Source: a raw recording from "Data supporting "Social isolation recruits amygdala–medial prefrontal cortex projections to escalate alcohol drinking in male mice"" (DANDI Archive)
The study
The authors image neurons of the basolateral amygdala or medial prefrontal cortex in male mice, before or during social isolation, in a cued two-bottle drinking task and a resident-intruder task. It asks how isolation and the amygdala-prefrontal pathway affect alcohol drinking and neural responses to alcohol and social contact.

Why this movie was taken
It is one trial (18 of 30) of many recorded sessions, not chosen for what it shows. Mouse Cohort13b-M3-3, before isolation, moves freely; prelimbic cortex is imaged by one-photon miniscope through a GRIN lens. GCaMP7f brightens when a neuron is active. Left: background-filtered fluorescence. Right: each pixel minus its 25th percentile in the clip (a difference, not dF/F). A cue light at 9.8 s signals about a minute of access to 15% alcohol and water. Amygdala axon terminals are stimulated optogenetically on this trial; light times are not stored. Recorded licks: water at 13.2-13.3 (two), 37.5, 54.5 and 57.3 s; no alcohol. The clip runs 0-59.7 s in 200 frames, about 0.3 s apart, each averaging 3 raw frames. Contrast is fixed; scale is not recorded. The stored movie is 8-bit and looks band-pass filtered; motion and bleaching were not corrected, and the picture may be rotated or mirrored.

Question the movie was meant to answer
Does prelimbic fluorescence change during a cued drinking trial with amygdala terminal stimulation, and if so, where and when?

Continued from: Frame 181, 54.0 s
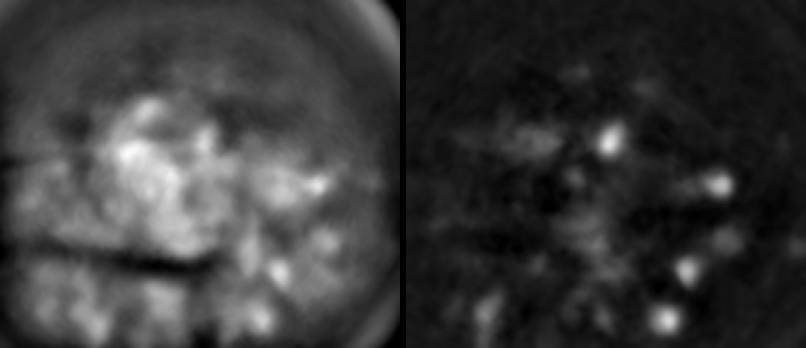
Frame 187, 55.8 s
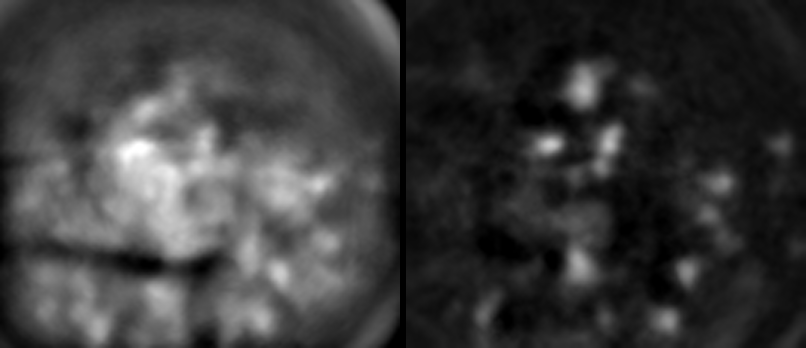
Prelimbic activity broadens across the 54.5 s water lick: new cells join within and above the bright cluster as earlier leaders wind down. In the cluster, a diffuse signal begins condensing by 54.3 s, before the lick, and becomes a compact, bright source by 55.8 s, in the filtered fluorescence too, so it probably reflects repeated spiking by one neuron. A source above the cluster follows, clear at 55.2 s and still climbing at 55.8 s. This later onset could fit consumption, but a single lick cannot separate it from turnover, movement or stimulation.

The tip-facing flank cell dims slowly. The neighbour on its side away from the vessel peaks at 54.3 s and wanes, and by 55.5 s a distinct small source appears on its opposite side, so at least two neighbours join in turn. The cells beyond and below the vessel tip fade, as calcium clears after reduced firing. A rounded glow above the vessel, wider than the compact cells, peaks near 54.6-54.9 s and wanes, probably from defocused cells or neuropil. A bright spot emerges afterwards on the vessel near its tip. The vessel barely moves meanwhile, so activity is likely, though changed blood absorption could contribute.

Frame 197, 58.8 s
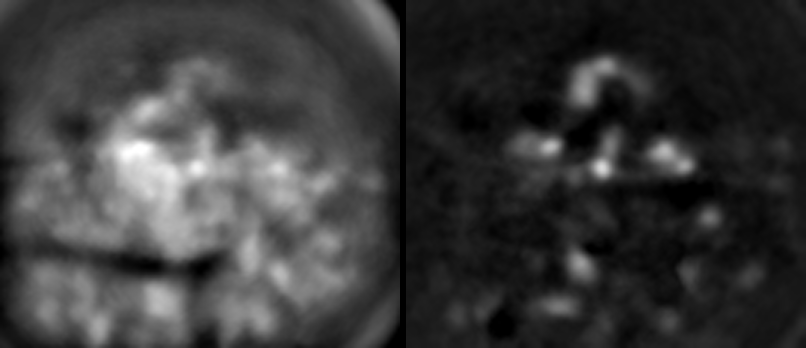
Prelimbic activity hands over to neighbouring cells around the 57.3 s water lick, with no field-wide rise. The small source beside the tip-facing flank cell jumps between 56.7 and 57.3 s and is brightest around 57.9-58.2 s, in the filtered fluorescence too, while the flank cell holds and then dims. This confirms a separate neuron, probably firing a strong burst, but its onset is too close to the lick to order them. A neighbour also joins the compact cluster cell by 57.3 s.

An adjacent pair between the cluster and the field edge beyond the vessel tip follows, weak at 58.2 s and strong by 58.8 s. This fits consumption, although one member glowed faintly at 56.4-56.7 s, and turnover or stimulation remains possible. The source above the cluster peaks near 56.7 s and fades as signal arcs away from it, probably from neighbouring cells or processes.

The spot on the vessel rises until 56.7-57.0 s and then decays smoothly, as expected for calcium clearing after a burst.

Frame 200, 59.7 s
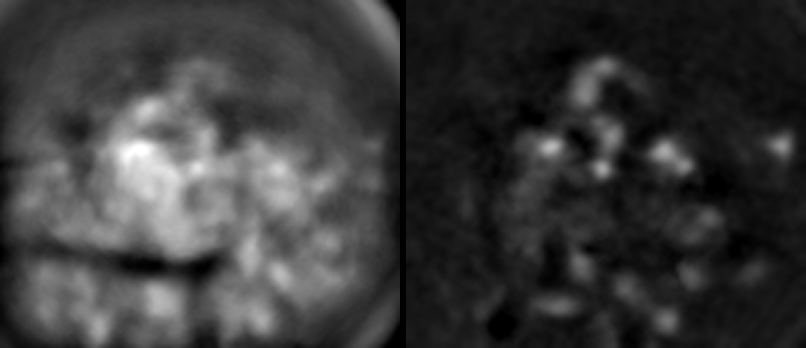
Prelimbic activity keeps turning over as the clip ends, about two seconds after the last water lick. Near the field edge, well beyond the vessel tip, a cell barely visible at 58.8-59.1 s is clear by 59.4 s and bright by 59.7 s, fitting the onset of a burst. Below the tip, a weaker source emerges from 59.1 s and the edge cell brightens again.

The flank cell's small neighbour dims steadily and the flank cell itself no longer changes, while its other neighbour, on the side away from the vessel, brightens again as it did near 54.3 s. The adjacent pair and the cluster cell stay bright, so they probably still spike; the cluster cell's neighbour, the arc and the spot on the vessel fade as calcium clears.

Across this trial, prelimbic fluorescence therefore changes in small, staggered groups before and after cue and licks, with no uniform response. Without light times or control trials, the contribution of amygdala terminals cannot be separated from behaviour or ongoing activity.

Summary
Prelimbic neurons fire in small, changing groups. Spikes admit calcium, GCaMP7f brightens, and the signal fades as firing wanes and calcium clears. Scattered cells were already active from 0 s. Around the 9.8 s cue, signal in a group beyond the vessel tip climbed from about 10.2 s to a peak near 11.1 s. By 13.2 s that group was waning, while two neighbouring cluster cells and a rounded source led as the mouse licked water. One of the pair stayed active beyond 16 s. Without licks, weak recruitment broadened at 27-30 s, then narrowed to a few strong cells by 32.1 s. A flank cell dominated around the 37.5 s lick, and two separate cells led at 47.7 s. An edge cell rose just before the 54.5 s lick, and further cells joined through 59.7 s. Shared excitation with local inhibition could produce such sparse turnover: in mouse brain slices, amygdala input excites prelimbic pyramidal cells and also evokes feed-forward inhibition (PMC9803354). The movie shows neither directly.

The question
The movie answers this partly. Prelimbic fluorescence clearly changes, in compact, roughly cell-sized sources and some broader glows, mainly in the cluster above the vessel, beyond its tip and near the field edge. The active set differs at 13.2, 32.1, 47.7 and 59.7 s. The clearest cue-adjacent rise is at 10.2-11.1 s. Averaged over all active sites, however, the signal shifts no more around the cue or any water lick than at other times in the clip. Some cells rise before licks (12.0-13.2, 36.6-37.2 and 52.8-54.0 s), so those licks did not trigger them. Comparable changes without licks, and before the cue, weaken any simple event-locked account. The effect of amygdala terminal stimulation is not answered, because light times are missing and there is no matched unstimulated trial from this session. A trial without stimulation in another mouse shows the same kind of patchy turnover, so the turnover by itself is no sign of stimulation. No alcohol lick was recorded, so alcohol responses cannot be judged.

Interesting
First, the same sites are reused in different contexts. A source well beyond the vessel tip is bright at about 1-3, 27-33 and 44-54 s, and an edge source near 31.5, 35.4, 50.1 and 54.0 s, each returning to nearly the same place. The cells may follow a recurring state or movement rather than licking. I am fairly sure of the reuse, less sure of its meaning, because overlapping cells could share a site. Motion-corrected source extraction across all 30 trials, with video tracking, would test this.

Second, adjacent cluster neurons start about a second apart (32.4 and 33.3 s), reach their peaks almost together, and then fade at different rates. This could reflect local excitation or different thresholds to shared input. The onset lag is fairly secure but its cause is not. Repeated lags, then two-photon stimulation of single cells, would help.

Third, some cells stay bright far longer than the quickest fades, which halve in little more than a second. An upper-edge cell stays above half its peak for over eight seconds (31.2-39.9 s), across the 37.5 s lick, suggesting persistent firing that might hold behavioural state. The cluster's upper cell (12.9-20.4 s) is a weaker example, because a neighbour joins it from 16.5 s. I am moderately sure; slow calcium clearance or overlapping cells could contribute. Spike recording with calcium imaging would test it.

